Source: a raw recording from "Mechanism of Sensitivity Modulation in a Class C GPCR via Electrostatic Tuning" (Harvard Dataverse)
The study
The authors use single-molecule FRET on the mouse calcium-sensing receptor (CaSR), a dimer. Receptors carrying 4-azido-L-phenylalanine at residue 451, on the upper lobe of the Venus flytrap domain (D451UAA sensor), were click-labelled with Cy3 (donor) and Cy5 (acceptor) on HEK293T cells, solubilised in detergent and tethered to a coverslip.

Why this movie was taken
It is one of four sample recordings, one field per condition: 3 mM EDTA (ligand-free control), 5 mM L-Trp, 10 mM Ca2+, and both ligands together (this one). No addition during the movie is recorded. TIRF, 100x, donor excitation (inferred). Panels show one area: left donor (green), middle acceptor (magenta, displayed 2.4x brighter), right merge. An isolated spot is typically one receptor; not all carry both dyes. More acceptor relative to donor means closer dyes; bleaching and blinking also change brightness. 300 frames, each the mean of 3 raw frames (raw 1-900 of 4772); about 90 ms per frame and 27 s in all if the default 30 ms exposure applies. Cropped, smoothed, background-subtracted; no correction for bleaching, drift or donor leakage. Pixel size unknown.

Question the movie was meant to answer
With both ligands present, how do donor and acceptor signals of individual receptors behave over time, and what do they suggest about the distance between the two labelled sites?

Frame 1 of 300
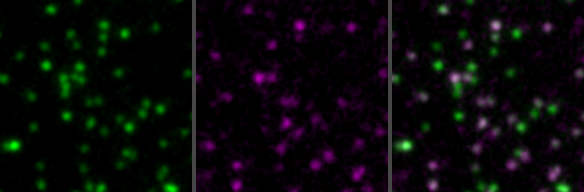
Each isolated spot is probably one calcium-sensing receptor, taken out of the cell membrane and held on glass, so what can move is the protein itself. CaSR works as a dimer: each subunit has an extracellular two-lobed Venus flytrap, joined through a cysteine-rich domain to a seven-helix membrane domain that couples to G proteins. From structural work, L-Trp binds in the cleft between the lobes and Ca2+ binds at several sites. Together they favour flytrap closure and a rearranged dimer interface that brings the lower parts of the subunits together. Cy3 and Cy5 at residue 451, one on each subunit, report the distance between the upper lobes.

Both ligands are presumably already bound and exchanging, so the movie should probe fluctuations around equilibrium, not the onset of activation. Many receptors already show Cy5 emission coinciding with Cy3, consistent with energy transfer across the dimer, although faint Cy5 signals could include donor leakage. Others show Cy3 with little Cy5: their dyes may be far apart, or they may lack a working acceptor. The mixture therefore reflects labelling as well as conformation. The brightest and the touching Cy3 spots may contain several receptors. One frame cannot separate these cases; opposite changes in the two dyes could.

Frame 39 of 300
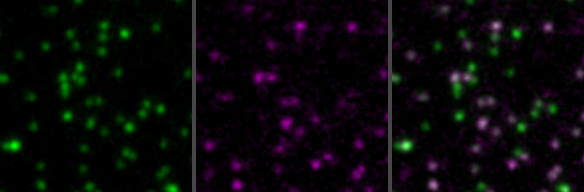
Most receptors keep roughly the same balance of Cy3 and Cy5 over these 3.4 s or so, so their upper lobes show no obvious lasting rearrangement. The paired receptors near the centre retain Cy5 emission, with flicker about as large between neighbouring frames as across the interval. This fits flytraps fluctuating around a ligand-bound equilibrium; motions faster than the roughly 90 ms average would be blurred into one intermediate ratio.

The clear events look photophysical. An isolated Cy3-dominated receptor left of the central cluster keeps its donor through frame 14, then is dark and stays dark. No Cy5 rises in its place, as lobes moving together should produce, so its donor probably bleached or entered a long dark state. Two neighbouring Cy3-dominated receptors at the lower edge behave differently: one disappears at frame 29 and stays dark, while the other is dark at frames 18-35 and then lights again, a donor blink of about 1.6 s. At the upper edge, a receptor abruptly loses more than half its Cy3 at about frame 33 but keeps most of its Cy5. Its neighbours do not dim, so excitation did not change; a donor that was feeding little energy to Cy5 probably went dark beside an intact dye pair.

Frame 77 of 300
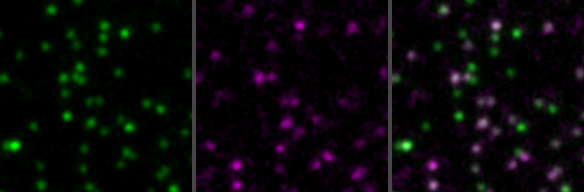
Most receptors keep their own Cy3/Cy5 balance for another 3.4 s or so, including the paired receptors near the centre, so lasting upper-lobe rearrangements remain rare. One candidate stands out: a receptor toward the lower left, steadily mixed until now, becomes Cy5-dominated in a single step at frame 40 and stays so. Its Cy5 grows by about two thirds while its Cy3 falls by only about an eighth. Upper lobes moving closer should take that energy from Cy3, so closer lobes alone explain it poorly; an acceptor becoming brighter fits better, perhaps with some change in transfer.

Dye loss continues. A mixed receptor left of the central cluster loses Cy3 and nearly all its Cy5 together at about frame 66, as expected when the donor feeding an acceptor bleaches; its Cy5 had therefore come from energy transfer. Between frames 52 and 58, one Cy3-dominated receptor disappears beneath the bright pair and another on the right, neither with a Cy5 rise. The brightest lower-edge spot loses about a third of its Cy3 near frame 68, supporting several donors there. The upper-edge receptor that had dimmed regains its Cy3 by about frame 51 with little change in Cy5, so its donor had been in a reversible dark state.

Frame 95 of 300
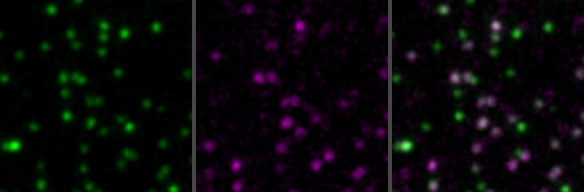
Two receptors now show clear opposite changes in their dyes, the sign of energy transfer being lost. One, near the upper right, keeps moderate Cy5 and weak Cy3 through frame 86. By frame 89-90 its Cy3 has about doubled and its Cy5 has fallen to near background, and both stay that way. Energy transfer was therefore quenching this donor, so its Cy5 came from a genuine donor-acceptor pair within transfer range. The near-complete, lasting loss most simply means that the acceptor bleached or went dark; upper lobes moving far apart is possible but less likely. The now-bright Cy3 leaves little Cy5, so donor leakage is small.

The other, the lower of the two stacked receptors at lower left, loses about a third of its Cy5 at frame 80 while its Cy3 brightens by about a fifth, and holds this level. Its upper lobes may have moved apart, but the spot is bright enough to contain two dye pairs, one of which may have lost its acceptor.

Two other Cy3-dominated receptors vanish without a Cy5 rise, one atop the central cluster by frame 89 and one on the right by frame 95, consistent with donor loss. The upper lower-left receptor remains Cy5-dominated, and most paired receptors only flicker.

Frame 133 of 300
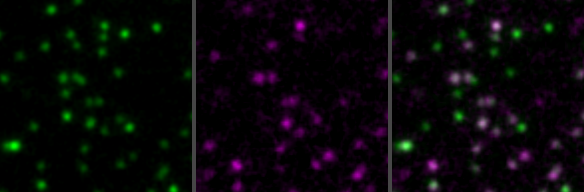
Most dye-paired receptors again keep their Cy3/Cy5 balance, consistent with upper lobes fluctuating around a ligand-bound equilibrium. The best candidate for real motion is the lower receptor of the Cy5-rich pair at lower right. Its Cy5 is strong at frames 101 and 120 but weaker at 108 and by 127, when its Cy3 is relatively stronger. Its two dyes tend to move oppositely from frame to frame, and its Cy5 swings more widely than in most other paired receptors, so more than camera noise is involved. Its lobes may be switching between closer and more separated states, but acceptor blinking would look the same, and no new level is established.

The lasting events are probably donor losses. A Cy3-dominated receptor beside that pair vanishes between frames 101 and 108, and one at the lower edge between 120 and 127, without lasting Cy5 gain. Right of centre, a mixed spot loses all its Cy3 at about frame 124, yet most of its faint Cy5 remains, falling only by about the share expected from donor leakage. That Cy5 was therefore not fed by the lost donor; it is probably an acceptor excited directly by the laser. The upper-right receptor stays Cy3-bright with almost no Cy5, making acceptor bleaching likelier than a brief blink.

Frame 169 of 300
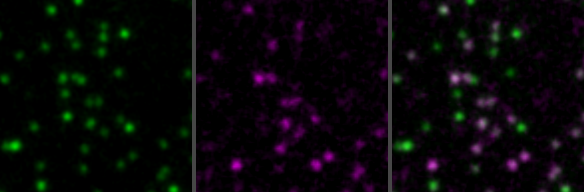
One receptor now makes a brief, reversible excursion toward higher energy transfer. In the touching mixed pair of the central cluster, the member on the right nearly matches its brighter neighbour in Cy5 at frames 141-150, about 0.8-0.9 s, while its Cy3 dips slightly; both then return to their former levels. Its upper lobes may have closed up and reopened. However, its Cy5 gains more than its Cy3 loses, so a temporarily brighter acceptor may contribute. The neighbour stays steady, which rules out a change in illumination.

Other lasting changes look like bleaching. The bright spot at the top loses about half its Cy3 and over a third of its Cy5 at frame 162; separating lobes should raise Cy3, so it probably lost one of several donors. The bright far-left spot loses about a fifth of its Cy3 and half its Cy5 near frame 155, as when a donor feeding an acceptor bleaches. The mixed receptor at the lower edge loses most of its remaining Cy5 at frame 151-152 as its Cy3 rises, most simply a second acceptor loss after the step at frame 80. The Cy3-bright upper-right receptor disappears near frame 165, as a lone donor would.

The lower receptor of the Cy5-rich pair regains strong Cy5 at frames 145 and 157-169, so its earlier decline was reversible.

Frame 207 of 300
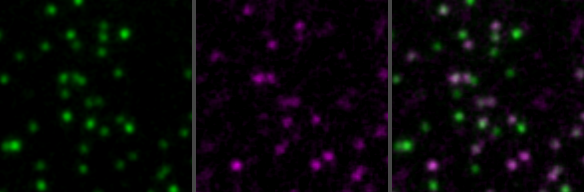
Three receptors lose energy transfer in this interval, most simply because acceptors bleach. The central one just below the side-by-side mixed pair has strong Cy5 and moderate Cy3 at frame 169. At frames 173-175 its Cy5 falls by nearly half while its Cy3 brightens, and this balance holds to 207. Its lower-right neighbour loses nearly all its Cy5 at frame 195-196 with a Cy3 rise, and a mixed receptor toward the lower edge does the same at 177. The central receptor's losses and gains are about as large as its neighbour's, and it began nearly twice as bright in both dyes. It therefore probably held two dye pairs, one of which lost its acceptor. Upper lobes moving partly apart in a single dimer is possible but not needed.

An upper-left Cy3-dominated receptor brightens by about half at frame 174 and stays so, with Cy5 rising slightly too. Lobe separation would lower Cy5, so a second donor lighting up or a change in Cy3 brightness is likelier. A bright Cy3 receptor nearer the top dims for one frame at 180 and returns about a fifth brighter.

The lower receptor of the Cy5-rich pair dips at 182 and recovers without an obvious Cy3 rise, which weakens the lobe-switching reading. Most other pairs only flicker, and no lasting donor loss stands out.

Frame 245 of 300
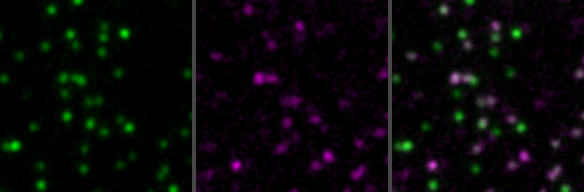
The receptors are in a quiet stretch: no clear Cy3 loss occurs over about 3.4 s, and nearly all dye pairs keep their earlier balance. Pairs whose dyes stay lit can therefore be read more safely as upper lobes holding a steady average separation. In the related full-length mGlu2, unliganded flytraps switch in under a millisecond (PMC8440590), so a steady level here could be an average over fast switching.

The clearest step is a gain, not a loss. The Cy3-dominated receptor just to the right of the touching mixed pair brightens by more than a third at frame 232-233 and stays so, with a small Cy5 rise. Because both signals rise, a donor returning from a dark state or a change in Cy3 brightness fits better than lobe motion.

The central receptor that shifted near frame 174 still has bright Cy3 and reduced Cy5 at 245. A state lasting more than 5 s argues against a passing flicker and fits loss of one acceptor among two pairs; lasting lobe separation remains possible. Its lower-right neighbour keeps Cy3 without recovering Cy5, which supports acceptor bleaching.

The lower receptor of the Cy5-rich pair stays strong in Cy5 until about frame 241, then weakens through 245 without an obvious Cy3 rise. A few frames cannot yet show whether this is a new state.

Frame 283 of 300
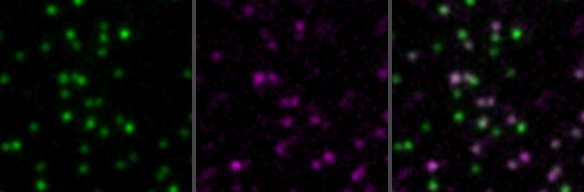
Most receptors again hold their Cy3/Cy5 balance, so their upper lobes keep a steady average separation, and the clear lasting event is donor loss. The brighter receptor spot of the far-left Cy3-dominated pair loses about a third of its Cy3 in one step near frame 252, then stays at the lower level without a Cy5 rise. It probably lost one of several donors.

A Cy3-only spot atop the central cluster is lit from about frame 249 to 262, roughly 1.2 s, and is gone by 264. It sits about where a receptor vanished by frame 89, so that receptor may have been in a long dark state rather than bleached; a different molecule is also possible.

The lower receptor of the Cy5-rich pair still flickers, with peaks at 251 and 264 and dips at 258 and 277, but around an average about a fifth lower than before frame 240. Its Cy3 hardly rises, so the lasting part of the change is probably a dimmer acceptor rather than separating lobes. The central receptor keeps its reduced Cy5 for about 9 s in all, as expected if one of two acceptors was lost, and the lower-left one stays Cy5-dominated. Persistence alone cannot separate lobe distance from changed dyes.

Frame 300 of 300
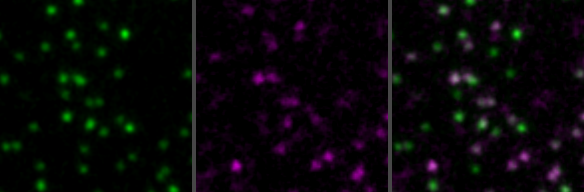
At the end of the movie most dye-paired receptors still hold their Cy3/Cy5 balance, and the two clear changes are donor losses. In the upper column of three Cy3-bearing receptors, the middle one vanishes between frames 286 and 289 without a Cy5 rise. The brighter spot of the far-left pair takes another lasting step down between 291 and 294, its third after those near 155 and 252, and again without Cy5 gain. Three separate steps make it almost certain that this spot held several donors.

The central receptor keeps bright Cy3 with reduced Cy5, now for over 10 s, and its lower-right neighbour has not recovered Cy5. The lower-left receptor stays Cy5-dominated. The lower receptor of the Cy5-rich pair flickers around its newly lowered Cy5 average.

Overall, with both ligands present, paired receptors probably keep a stable average upper-lobe separation within energy-transfer range. Much of the apparent variety between spots can come from different numbers of donors and acceptors. Faster switching would be averaged away, and whether the ligands set that separation requires comparison with the EDTA and single-ligand fields.

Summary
CaSR is a dimer whose Venus flytraps bind L-Trp between their lobes, while Ca2+ binds at several sites. From structural work, both ligands together favour closed flytraps and a rearranged dimer interface that activates the membrane domains (PMC8115157, PMC8476121). Energy transfer between Cy3 and Cy5 at residue 451 reports upper-lobe separation.

Ligand was presumably bound throughout, so the receptors were probably near equilibrium. Over about 27 s (assumed timing), most dye-paired receptors flickered around a steady Cy3/Cy5 balance. Two changes stand out as possible motion: a lower-left receptor became Cy5-dominated in one step at frame 40 (about 3.6 s) and stayed so, and one member of the touching central pair showed higher Cy5 for under a second at frames 141-150 (about 13 s), then returned.

Most other lasting changes looked photophysical. Acceptors were lost, with Cy3 rising, in an upper-right receptor at frame 89 (8 s), a lower one at 177 (16 s) and a central one at 196 (18 s). A lower-edge spot at 80 and 152 and a central spot at 174 lost Cy5 in partial steps, as spots with two dye pairs would. Other receptors lost Cy3 without gaining Cy5, and the bright far-left spot lost donor signal in three steps, near 155, 252 and 292.

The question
The movie answers partly. With both ligands present, most paired receptors show persistent Cy3 and Cy5 with short flicker, as the central pairs do in frames 1, 77, 169, 245 and 300. Their upper lobes probably keep a steady average separation within transfer range. The opposite dye changes at 89, 177 and 196 show real energy transfer, but most likely ended by acceptor loss. In the steps at 40 and 141-150, Cy5 gains more than Cy3 loses, so acceptor brightness probably contributes. Similar Cy5 jumps occur in the EDTA and L-Trp fields, so they are not specific to both ligands. Exact distances and switching faster than about 90 ms cannot be judged without fully corrected traces, and one field per condition cannot settle the effect of the ligands.

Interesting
1. Apparent transfer efficiency at the start, corrected only for donor leakage, has a median of 0.34 in 16 isolated pairs here, against 0.41 in EDTA (23 pairs), 0.40 in Ca2+ (13) and 0.40 in L-Trp (6). Both ligands together might hold the upper lobes slightly farther apart or turned differently; in mGlu2, amino-terminal labels also transfer less in the active state (PMC8440590). Brightness differs between fields and direct acceptor excitation is uncorrected, so confidence is modest. Many fields per condition with alternating laser excitation would test it.

2. The touching central pair's brief Cy5 burst is the clearest reversible change. It could be flytraps visiting a closer arrangement or an acceptor visiting a brighter state. The burst is clear, but its cause is uncertain. Direct acceptor excitation during such bursts, and swapped dye pairs, would separate the two.

3. An upper-left Cy3 receptor brightens by about half at frame 174, and one beside the touching pair by more than a third at 233, each with a small Cy5 rise. A second donor may have left a dark state, or local protein motion may have altered Cy3's brightness. The steps are certain, but a conformational cause is speculative. Donor-only receptors, with lifetime and polarization measured with and without ligand, would test it.

